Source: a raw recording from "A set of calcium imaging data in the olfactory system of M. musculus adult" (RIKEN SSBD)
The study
Two-photon GCaMP imaging in living adult mice of olfactory sensory neurons and of mitral/tufted (M/T) cell dendrites in olfactory bulb glomeruli, under controlled nasal airflow and odor. The collection varies airflow rate, odor, dilution, and periodic versus continuous airflow.

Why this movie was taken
It is one trial of many, not chosen for what it shows. M/T cells (dendrites in glomeruli, inferred) express GCaMP (variant not recorded; brighter when calcium rises). Inferred from labels: odor 'Hex' (hexanoic acid or hexanal) 1:100; periodic airflow, one artificial sniff per 0.6 s. Stimulus times are not recorded; odor onset at about 54 s is inferred from other trials in the series. Both panels show the same 509 x 24 µm strip. Top: fluorescence (gray). Bottom: dF/F against the 47-52 s mean: black no change, red +30%, yellow +80%, white +150% or more (clipped), blue -25%, cyan -50%. 207 frames, 0.106 s apart, each the mean of 3 scans, cover 47.0 to 68.8 s of a 76 s recording. The dF/F is blurred; there is no motion or bleaching correction, so movement or focus shifts can mimic signal changes.

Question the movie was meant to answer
Does fluorescence in the strip change with the airflow cycle or around the inferred odor time, and if so where, when and in which direction?

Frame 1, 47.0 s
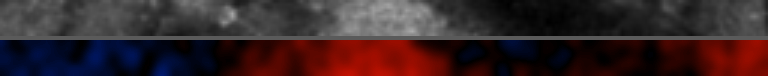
Mitral and tufted cells are the output neurons of the olfactory bulb. Each usually sends one apical dendrite into a single glomerulus, where its tuft receives glutamate from the axons of sensory neurons sharing one odorant receptor, while periglomerular and short-axon cells shape or suppress that drive. GCaMP in the tufts reports the resulting calcium entry. In other work, rhythmic airflow paces sensory neurons even without odor, partly through mechanosensation (PMC7378796), so glomeruli can follow the sniff rhythm in clean air. This trial asks whether puffs every 0.6 s pace these dendrites, and how Hex, expected near 54 s, changes them.

Before the inferred odor, the glomeruli are already in different states. The brightest patch, about 75 µm wide and so probably one glomerulus cut by the strip, sits roughly 20% above its own 47-52 s mean, as does tissue at the end of the strip beyond the dim gap. The neuropil at the opposite end lies slightly below its mean. A small bright body between that end and the central glomerulus may be a tufted cell soma. Such local differences suggest that ongoing or airflow-driven input differs between glomeruli, but one frame cannot separate a sniff phase from spontaneous activity or a focus shift.

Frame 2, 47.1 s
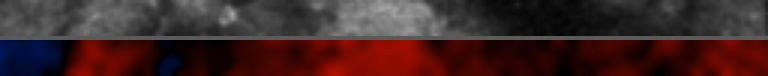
A second glomerular territory probably joins the activity. Near the end of the strip that began below its mean, a patch of dendrites about 55 µm wide swings from slightly below its 47-52 s mean to clearly above it within 0.1 s, and its raw fluorescence brightens too. The neuropil just outward stays low, so the rise stops at a fairly sharp border. That is what a glomerulus boundary would produce: tufts within one glomerulus share sensory input and, in other work, are synchronised by gap junctions and glutamate spillover, whereas their neighbours listen to other receptors.

The central glomerulus stays elevated, so the two are not rising in step; it may have started earlier or receive stronger drive. The probable soma holds its place, arguing against a large sideways shift, though not against a focus change. A puff-driven response is possible, but only recurrence every 0.6 s would separate it from spontaneous bursting.

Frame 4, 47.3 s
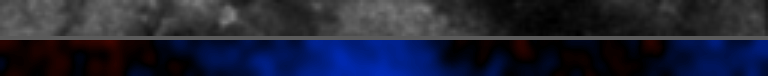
The central glomerulus empties of its calcium signal quickly: its tufts fall from about 20% above their 47-52 s mean, through roughly the mean, to about 13-15% below it in 0.2 s, and raw fluorescence dims too. Tissue at the end beyond the dim gap falls with it. Dipping below the mean need not mean active inhibition; if these dendrites cycle with the puffs, the mean lies between peak and trough. Waning sensory drive and calcium extrusion probably produce the fall, perhaps hastened by periglomerular inhibition.

The second territory lags, staying elevated for another 0.1 s before settling near its mean. The neuropil outward of it instead climbs from below its mean to about or slightly above it, so the border noted earlier reflects different timing, not silence there. Staggered phases fit glomeruli with different sniff latencies. Still, so fast a drop is demanding for GCaMP, and a tilting focus shift could contribute even though the probable soma stays put.

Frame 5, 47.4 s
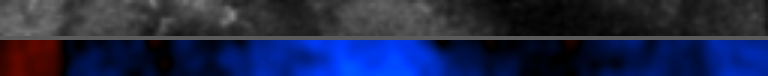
The outermost glomerular territory now runs opposite to the rest of the strip. Its dendrites, which had climbed to about their mean, rise to roughly 10% above it and brighten in raw fluorescence, while the neighbouring second territory slips slightly below its own mean. The border, about 40 µm in from that end, is sharp, as expected if each territory hears its own receptor's axons.

The central glomerulus keeps losing calcium signal, its core now about 25% below its mean. The fall is smaller than in the preceding steps, so these tufts are probably nearing a trough as drive wanes and calcium is extruded. Tissue beyond the dim gap stays low with it.

Opposite changes in neighbouring territories argue against a uniform brightness loss and fit staggered responses to one puff. However, fine processes near the probable soma look crisper now, so a tilting focus shift remains possible. Less than one 0.6 s cycle has passed, so rhythm is still untested.

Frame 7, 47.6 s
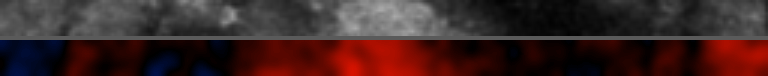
The central glomerulus fires up again about 0.6 s after its first peak, the interval expected if each puff drives it. Its mitral/tufted tufts climb from about 25% below their 47-52 s mean to slightly above it in 0.1 s, then to about 20% above in the next 0.1 s, and raw fluorescence brightens sharply within the glomerulus border. Tissue beyond the dim gap rises with it. Probably the puff excites sensory axons mechanically, and their glutamate, directly or through external tufted cells, reopens calcium entry in the tufts.

The sequence of territories repeats too: the outermost one falls from about 10% above its mean to slightly below, while the second dips, then begins to rise after the central glomerulus. This nearly restores the 47.0 s pattern, favouring puff-locked phases over random bursts. One recurrence is thin evidence, though, and movement tied to breathing or the puff could also repeat, despite the probable soma staying put.

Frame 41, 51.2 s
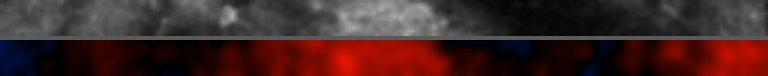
The central glomerulus is still following the airflow about six puffs later, with no clear loss of strength. Its mitral/tufted tufts again peak about 20% above their 47-52 s mean and, within the latest cycle, sink about 20-25% below it before recovering. The fall takes roughly 0.3-0.4 s, but most of the rebound comes in a single 0.1 s step, as expected if a brief burst of sensory glutamate opens calcium entry and slower extrusion follows.

The order of territories also persists: the second peaks 0.1 s or so after the central one, as that passes toward its mean, and the outermost is highest near the central trough. This strengthens the case for fixed, glomerulus-specific sniff phases. The probable soma keeps its place and changes by only about a tenth, in step with the glomerulus beside it, which makes a whole-field focus shift less likely, though local puff-locked movement remains possible.

Since Hex is not expected until about 54 s, this is probably the airflow-driven baseline, apparently with little adaptation.

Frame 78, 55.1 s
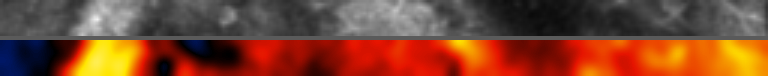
Odor now appears to be driving these glomeruli well beyond their airflow rhythm. At 54.6 s the central tufts recover from an ordinary trough to about +27%, already at the top of their usual range. Within the next 0.1 s they exceed +80% and then reach about +95%; tissue beyond the dim gap climbs to +80%, then about +120%, and the second territory leaps from slightly above its mean to about +130%, parts of it beyond the +150% clip. This fits Hex receptors adding sensory glutamate to the puff-driven input, close to the inferred onset.

The second territory, formerly a weak follower of the central one, now responds most strongly and reaches its height no later. By 55.1 s the central tufts have fallen to about +30%, while the second remains near +80%. Stronger drive could explain this, but so could its later place in the puff cycle.

The outermost territory does not join in: it lies only about 5% below its mean, but the positive phase it showed at each earlier puff is missing. Lateral inhibition or reduced sensory drive is possible; one cycle cannot tell. Selective gains with a sharp border and a stationary probable soma make movement an unlikely main cause.

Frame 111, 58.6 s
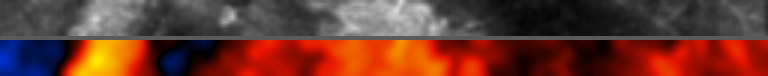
Hex keeps driving the glomeruli puff by puff, but the drive is weakening. The central tufts crest near +115-120% on the early puffs after 55.1 s and near +80% in the latest cycle, while their troughs stay around +30-45%, above their usual pre-odor peak. Calcium probably no longer clears between puffs because Hex keeps adding sensory glutamate. The second territory swings more deeply relative to its peak, now from about +20% to +70%, after cresting near +100% at 55.6 s. In other work, glutamate input to these dendrites often adapts during an odor (PMC8059884), so waning sensory drive may be enough.

The second territory again peaks 0.1-0.2 s after the central one, so its apparent loss of lag belonged to the first odor puff alone. Tissue beyond the dim gap crests about 0.1 s before the central one, earlier than it did in clean air. The probable soma also flashes with each puff, at first about doubling, so it is probably a living, odor-driven cell.

The outermost territory drifts to roughly 10% below its mean and has nearly lost its positive phase. Odor-recruited lateral inhibition could do this, but in other work such suppression usually came with less glutamate input (PMC8059884), and bleaching is not excluded. Focus is a poor explanation for the staggered rhythm, because neighbouring territories keep different phases while the soma holds its place.

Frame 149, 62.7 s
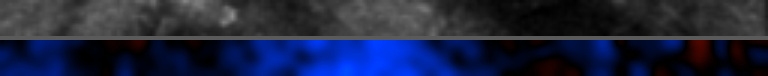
The odor drive ends, but not at the same moment in every glomerulus. The second territory gives its tenth odor peak, about +50%, at 60.3 s and is back at its mean by 60.8 s. The central tufts still reach about +60% at 61.1 s, +43% at 61.7 s and only +11% at 62.2 s, then lie some 20% below their mean by 62.7 s. Tissue beyond the dim gap holds on longer, cresting near +30% at 62.3 s before falling to its mean. Hex delivery probably stopped near 60.5 s, with lingering odor or slow recovery prolonging activity in the more sensitive glomeruli; in other work, some glutamate responses return slowly to baseline after odor offset (PMC8059884).

The central glomerulus also changes its timing. From 61 s its peaks come nearly half a cycle, about 0.25-0.3 s, later in the 0.6 s rhythm than before or during odor. The second territory, now a small ripple just below its mean, keeps its old phase, so the airflow clock has probably not shifted. Altered sensory drive or inhibition in the central glomerulus could delay it; the movie reports neither.

The outermost territory regains its positive phase, reaching about +15% at 61.8 s, so its odor-period depression was largely reversible. That fits lifted inhibition or returning sensory drive better than bleaching. It now peaks with the central tufts because they have moved, not because it has.

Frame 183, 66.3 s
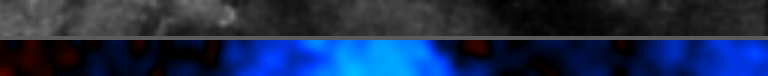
The central glomerulus sinks below its pre-odor level and stops following the airflow. Its puff response shrinks from 62.7 s and is almost gone after about 63.5 s, while the tufts slide smoothly to about 35-40% below their 47-52 s mean, leaving a ripple of only 1-2%. This lies below their pre-odor troughs, so ongoing calcium entry between puffs has probably fallen too. Tissue beyond the dim gap also goes flat, about 20% below its mean.

The airflow itself has probably not ended, because neighbours keep its 0.6 s rhythm. The outermost territory and a patch just outward of the probable soma pulse together, up to about +20% around 63.5-64.1 s and +10% at 65.9 s. The second territory between them swings between roughly -12% and -3%, still at its own earlier phase, about 0.2 s ahead of them. In a companion trial of the same strip under continuous airflow, these regions show no such post-odor rhythm, yet the central tufts still fall below baseline.

Sensory adaptation or post-odor inhibition therefore explains the central silence better than lost puffs. In other work, prolonged odor exposure weakens later glomerular responses through reduced sensory input (PMC4585128), and inverted post-odor activity can outlast the stimulus (PMC13066794). Such local rhythms, with the soma in place, argue against uniform bleaching or a whole-field focus shift.

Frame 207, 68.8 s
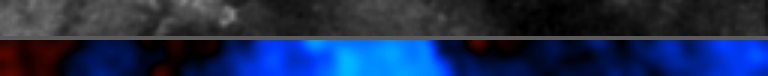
The central glomerulus remains silent while its neighbours still follow the puffs, which supports a local loss of response. Its mitral/tufted tufts stay about 35-42% below their 47-52 s mean with at most a 1-2% ripple, and the end of the strip beyond the dim gap also stays low and flat, about 20-25% below. The outermost territory and the patch beside the probable soma stay near or slightly above their means, so uniform bleaching would not explain this selective low level.

Those two regions pulse together at 67.1, 67.7 and 68.4 s, about 0.6 s apart. The strongest pulse reaches about +25% in the outermost territory and +14% in the patch; that at 68.4 s reaches only about +7-8%. The second territory peaks between them, at 67.0, 67.5, 68.2 and 68.7 s, in its usual phase. Puff-driven sensory input is therefore the likeliest pacemaker, perhaps relayed by external tufted cells.

Movement at the puff rate could add to these small changes, and may account for the faint ripple elsewhere in the strip, but it would not easily make neighbouring territories rise in turn. The small upturn in the last 0.2 s is too incomplete to count as a separate burst.

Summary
Mitral and tufted dendrites receive glutamate from sensory axons within glomeruli, so GCaMP reports calcium entry driven by each glomerulus's input. From 47.0 to about 54.5 s, the central tufts cycled between roughly +20% and -25% of their mean every 0.6 s, matching the puffs. Probably the puffs excited sensory axons mechanically. The second territory peaked about 0.1 s later, and the outermost near the central trough.

At 54.6-54.8 s, close to the inferred odor onset, calcium jumped to about +95% in the central glomerulus, +130% in the second and +120% beyond the dim gap. All kept rippling with the puffs while the response weakened; the outermost territory sank by about 10%, through inhibition or reduced sensory drive. After ten odor peaks the second territory collapsed near 60.5 s, while the central tufts decayed until about 62 s and tissue beyond the gap slightly longer. The central tufts then settled 35-40% below their mean, nearly without rhythm. The outermost and second territories and the patch beside the probable soma still pulsed every 0.6 s, so airflow probably continued and the central glomerulus had adapted or was inhibited.

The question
Yes on timing, place and direction. Before odor, the strip oscillates at 1.67 Hz, strongest in the central glomerulus, with the outermost territory nearly opposite. Near 54.6 s, fluorescence rises abruptly in the central and second territories and beyond the gap, while the outermost falls. Rhythm continues during odor. After it, the rhythm fades by about 63.5 s in the central glomerulus and 64 s beyond the gap, but persists to the end in the outermost and second territories and the patch. In the companion trial of the same strip under continuous airflow, no 0.6 s rhythm appears before or after the odor, only during it, which ties the rhythm to airflow rather than breathing. Cause is less certain: stimulus times are unrecorded, each condition is one uncorrected trial, and puff-locked movement could add to the rhythm. Selective changes with different phases argue against movement alone.

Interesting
1. Odor may shift the central glomerulus's sniff phase. After about 61 s its peaks came 0.25-0.3 s later in the cycle, nearly half a cycle, while the second and outermost territories kept their phases. Lingering odor, altered sensory drive or inhibition could explain this. Confidence is moderate for the shift, because only about four cycles show it, and low for its cause. Test: faster imaging, repeated trials, recorded valve times and simultaneous sensory-axon imaging.

2. The outermost territory is suppressed during odor. It lost its positive phase and recovered it after about 60.6 s. Neighbours may inhibit it, but in other work suppressed mitral/tufted calcium nearly always came with reduced glutamate input (PMC8059884). Confidence is moderate for the suppression, low for its cause. Test: image its sensory axons, vary odor concentration, and block GABA receptors locally.

3. Post-odor silence is selective. The central tufts stayed low while neighbours still followed the puffs, and they also fell below baseline under continuous airflow, by about 28%. Sensory adaptation or lasting inhibition could do this; inverted post-odor activity is known in mice (PMC13066794). Confidence is moderate for selectivity, low for the mechanism. Test: record until recovery, image sensory axons, and add a calcium-insensitive reference dye.

